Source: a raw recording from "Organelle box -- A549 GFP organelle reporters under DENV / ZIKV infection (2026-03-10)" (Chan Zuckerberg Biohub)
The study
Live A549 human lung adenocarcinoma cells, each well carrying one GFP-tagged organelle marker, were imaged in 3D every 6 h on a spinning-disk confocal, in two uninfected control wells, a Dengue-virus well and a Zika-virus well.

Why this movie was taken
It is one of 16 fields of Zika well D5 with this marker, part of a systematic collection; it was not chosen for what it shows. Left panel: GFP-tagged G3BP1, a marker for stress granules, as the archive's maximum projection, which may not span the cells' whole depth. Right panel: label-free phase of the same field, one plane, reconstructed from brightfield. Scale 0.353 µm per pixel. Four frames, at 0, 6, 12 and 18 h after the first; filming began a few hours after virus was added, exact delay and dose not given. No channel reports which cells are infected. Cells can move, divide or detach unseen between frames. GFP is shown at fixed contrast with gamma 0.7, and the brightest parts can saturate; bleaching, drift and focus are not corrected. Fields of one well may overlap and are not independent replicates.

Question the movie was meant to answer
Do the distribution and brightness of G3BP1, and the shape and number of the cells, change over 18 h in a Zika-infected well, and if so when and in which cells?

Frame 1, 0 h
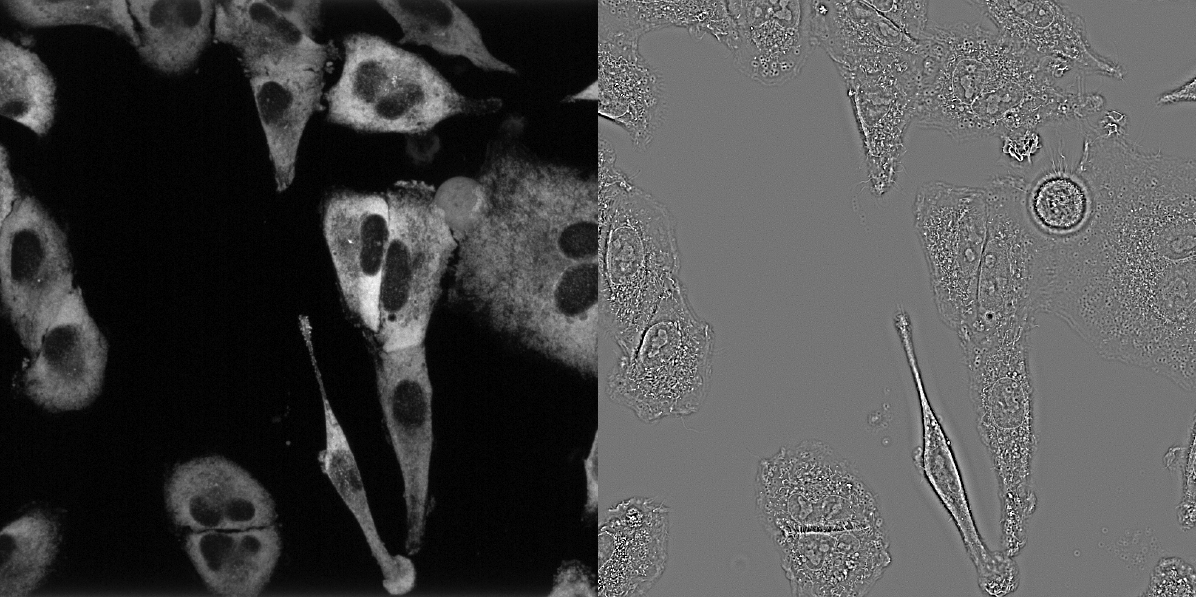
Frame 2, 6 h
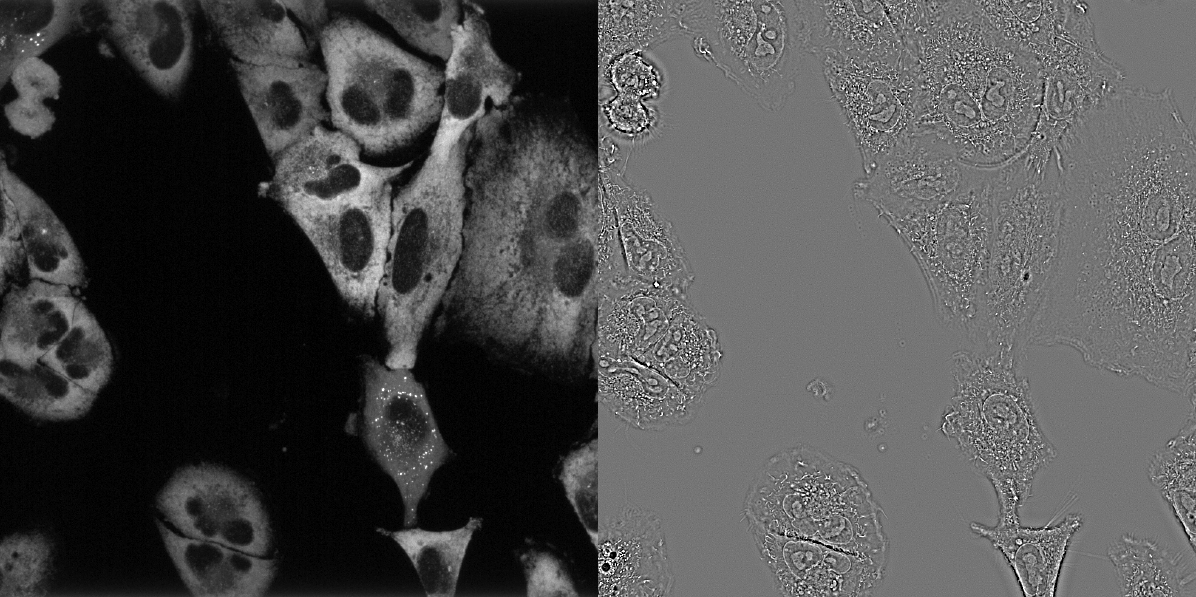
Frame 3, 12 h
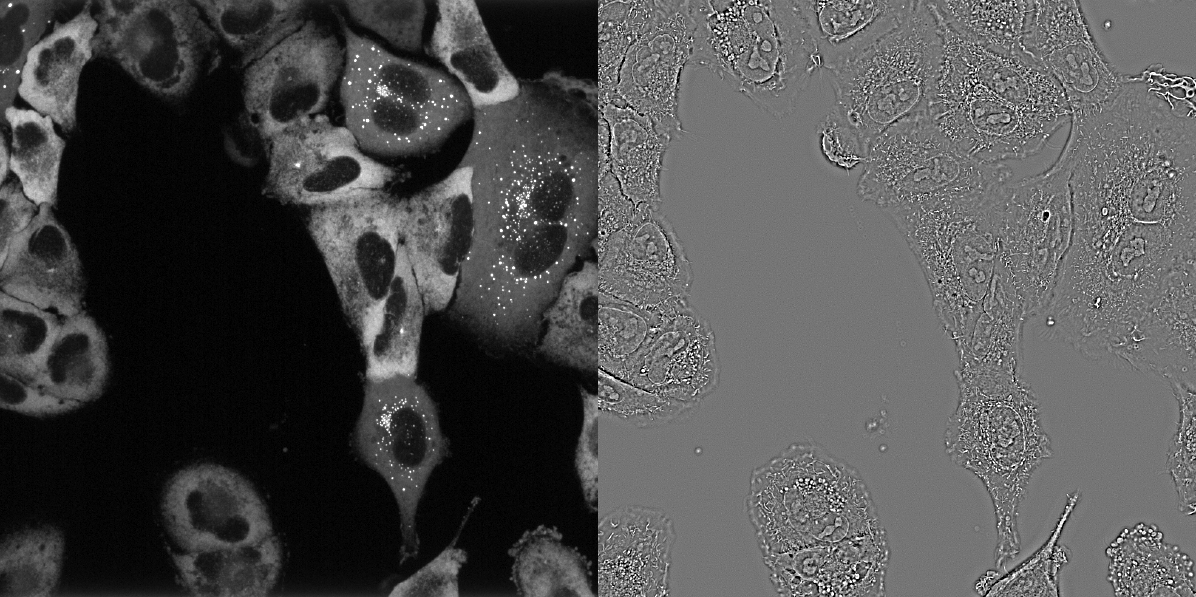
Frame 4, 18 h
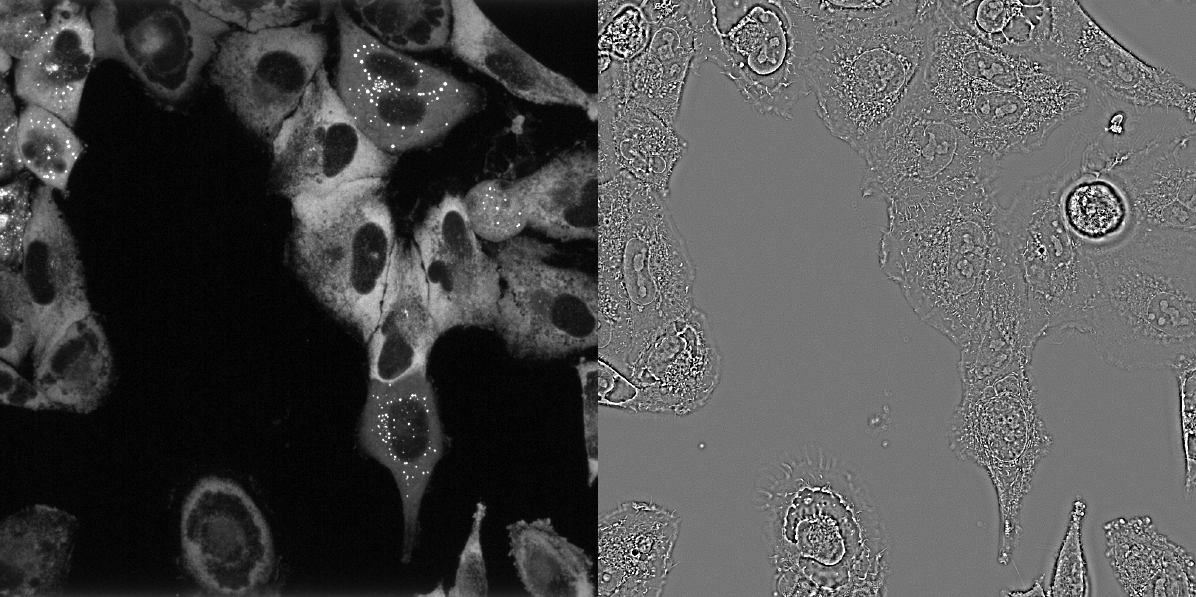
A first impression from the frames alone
G3BP1 moves into the nuclear indentation without forming granules. The area beside the indented nucleus is dimmer in G3BP1 than its surroundings at 6 h, brighter at 12 h, and about twice as bright as the outer cytoplasm at 18 h, while hollows open around it. The reversal suggests relocation rather than a fixed thickness difference. Zika gathers ER into a perinuclear replication compartment and G3BP1 is reported with its replication complexes, so this may be G3BP1 captured by virus. A cell centre that thickens as vacuoles push cytoplasm inward could also do it.

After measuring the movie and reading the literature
Smooth G3BP1 core grows beside a dented nucleus
In one cell of a Zika-treated well, a smooth spot of the stress-granule protein G3BP1, roughly 5 to 8 micrometres wide, brightens from 6 to 18 hours inside a dim zone in the dent of the nucleus, as the cell hollows out around it; the cause is untested.

What would settle the cause could not be run: there is no viral, ER or centrosome marker, no z-stack and no free-GFP control. So the change is seen, the mechanism is untested, and a maximum projection could itself produce part or all of the brightening through height or focus.

The change was followed in one cell. Its nucleus keeps its kidney shape and nucleoli from 6 to 18 h. After undoing the display gamma, G3BP1 in the dent rises from 0.12 to 0.19 to 0.26, while cytoplasm below the nucleus falls from about 0.25 to 0.13. At 18 h the core is 1.4 to 2.3 times the outer cytoplasm, by patch. At 12 h it only equals the farther cytoplasm. The field mean is flat, the core is unsaturated and nuclear signal does not rise, so bleaching, display and haze are not the cause.

The dent as a whole does not brighten. A compact core does, 21 then 52 µm2 above a fixed level, and on its cytoplasmic side it is separated from outer cytoplasm by a strip that stays dim. Zika and dengue are reported to build a ring-shaped membrane compartment around the centrosome beside a bean-shaped nucleus (PMC8699624). If the dim zone is that compartment, the bright body may sit in its hole. This is inference. It weakens, but does not exclude, capture of G3BP1 by replication membranes, since dsRNA lies near the core and G3BP1 was found with dsRNA in fixed Huh7 cells (PMC6613768).

The main rival is shape: the centre rounds up as the rim thins. One comparison cell speaks against shape alone: the bottom cell collapses in the same way, yet its dent stays dim (0.08-0.10 against 0.23-0.26). Another vacuolating cell is ambiguous, with its zone slightly above its sampled cytoplasm (0.103 against 0.074-0.086). A bright core is therefore clear in 1 of 4 vacuolating cells sampled here.

Similar cores appear at single time points in 2 of 5 other movies: one dengue-well cell (0.29 against a 0.11 surround, no ring of hollows) and one dying Zika-well cell (0.37, possibly a granule remnant), only 1.3 and 1.2 times their brightest nearby cytoplasm. Three uninfected hits viewed were pinched cytoplasm, but that search was not exhaustive, and dents are about as dim in uninfected fields.

The record has no paper. Compartment, nuclear shape, vacuoles and G3BP1 at Zika replication sites are published. What is left as new is one smooth G3BP1 core brightening in a live cell, worth a z-stack and free-GFP check.

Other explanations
1) Geometry/focus, about 35%: the centre rounds up and fills the section while the outer cytoplasm thins. FOR: strong phase rim at 18 h; outer cytoplasm falls from 0.25 to 0.13; maximum projection. AGAINST: adjoining zone is at 0.11 when the core is already raised at 12 h; the bottom cell also collapses within hollows, yet its zone is 0.08-0.10 against rim 0.23-0.26 (1 comparison cell); the DENV cell with a core shows no ring of hollows. 2) Specific capture of G3BP1 by replication membranes or dsRNA, as first proposed, about 13%. FOR: G3BP1 colocalises with dsRNA and cofractionates in fixed Huh7 (PMC6613768); dsRNA lies near the core. AGAINST: most of the zone stays G3BP1-poor. 3) Aggresome or dying-cell inclusion at the centrosome, about 10%: Zika and West Nile form aggresome-like clusters in A549 (PMC13288479); G3BP1 content unknown. 4) Display, bleaching, saturation or mistaken identity, about 2%: flat field mean, unsaturated core, conserved nucleoli.

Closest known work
Nearest: PMC8699624 (opened, passages read): Zika toroidal viroplasm, centrosome in core, bean-shaped nucleus, also DENV; no G3BP1 in the passages returned, different cells. PMC6613768 (opened): G3BP1 with Zika dsRNA, envelope and replication fractions, fixed Huh7; no time course or core. Left as new: a smooth G3BP1 core brightening over time in a live A549 cell, n = 1. Others opened: PMC13517270: NS3 alone builds a similar compartment. PMC10754076: live ER gathering into 50-300 µm2 perinuclear compartments; ER marker. PMC13288479: aggresome-like clusters in A549; G3BP1 shown as granules in West Nile. PMC10830107: G3BP1 excluded from the SARS-CoV-2 replication organelle and condensing Zika RNA. PMC6971992: review of Zika vacuolisation; Monel 2017 cited there, not opened.

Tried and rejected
Against my reading: (a) of 3 other vacuolating cells sampled in this field, two have dim zones (bottom 0.088 against 0.18-0.26; top 0.054 against 0.136, its other two patches fell in hollows), but the left cell's zone (0.103) is above its sampled cytoplasm (0.074-0.086), where hollows may lower the reference; so it is ambiguous, and may favour plain geometry. A ZIKV_0 cell: 0.10 against 0.06-0.175. (b) The ZIKV_0 core lies in a visibly dying, crowded cell, has small bright specks, and granules occupied nearby cells at 12 h; it may be a granule remnant. It is only 1.2 times the brightest side cytoplasm (0.37 against 0.305). The DENV core is 1.3 times its right-hand cytoplasm (0.29 against 0.22), and neither cell was tracked; no such distinct core is seen at that DENV site at 18 h. (c) Concavity ratio over six movies: medians 0.2-0.7, infected and uninfected alike; this cell gave only 0.65, 0.87, 1.01 because the measure mixes core, dim zone and hollows. (d) Core detector: finds the target at 18 h (2.11), did not list it at 12 h, and fires on pinched cytoplasm and granules in every condition; used only to choose crops. (e) Area above 0.16 in a fixed box was 518, 357, 414 px at 6, 12, 18 h: no rise overall, since at 6 h it counts ordinary cytoplasm. (f) Whole-image registration gave implausible shifts. Whole-cell GFP budget not possible: cell cut by image edge.

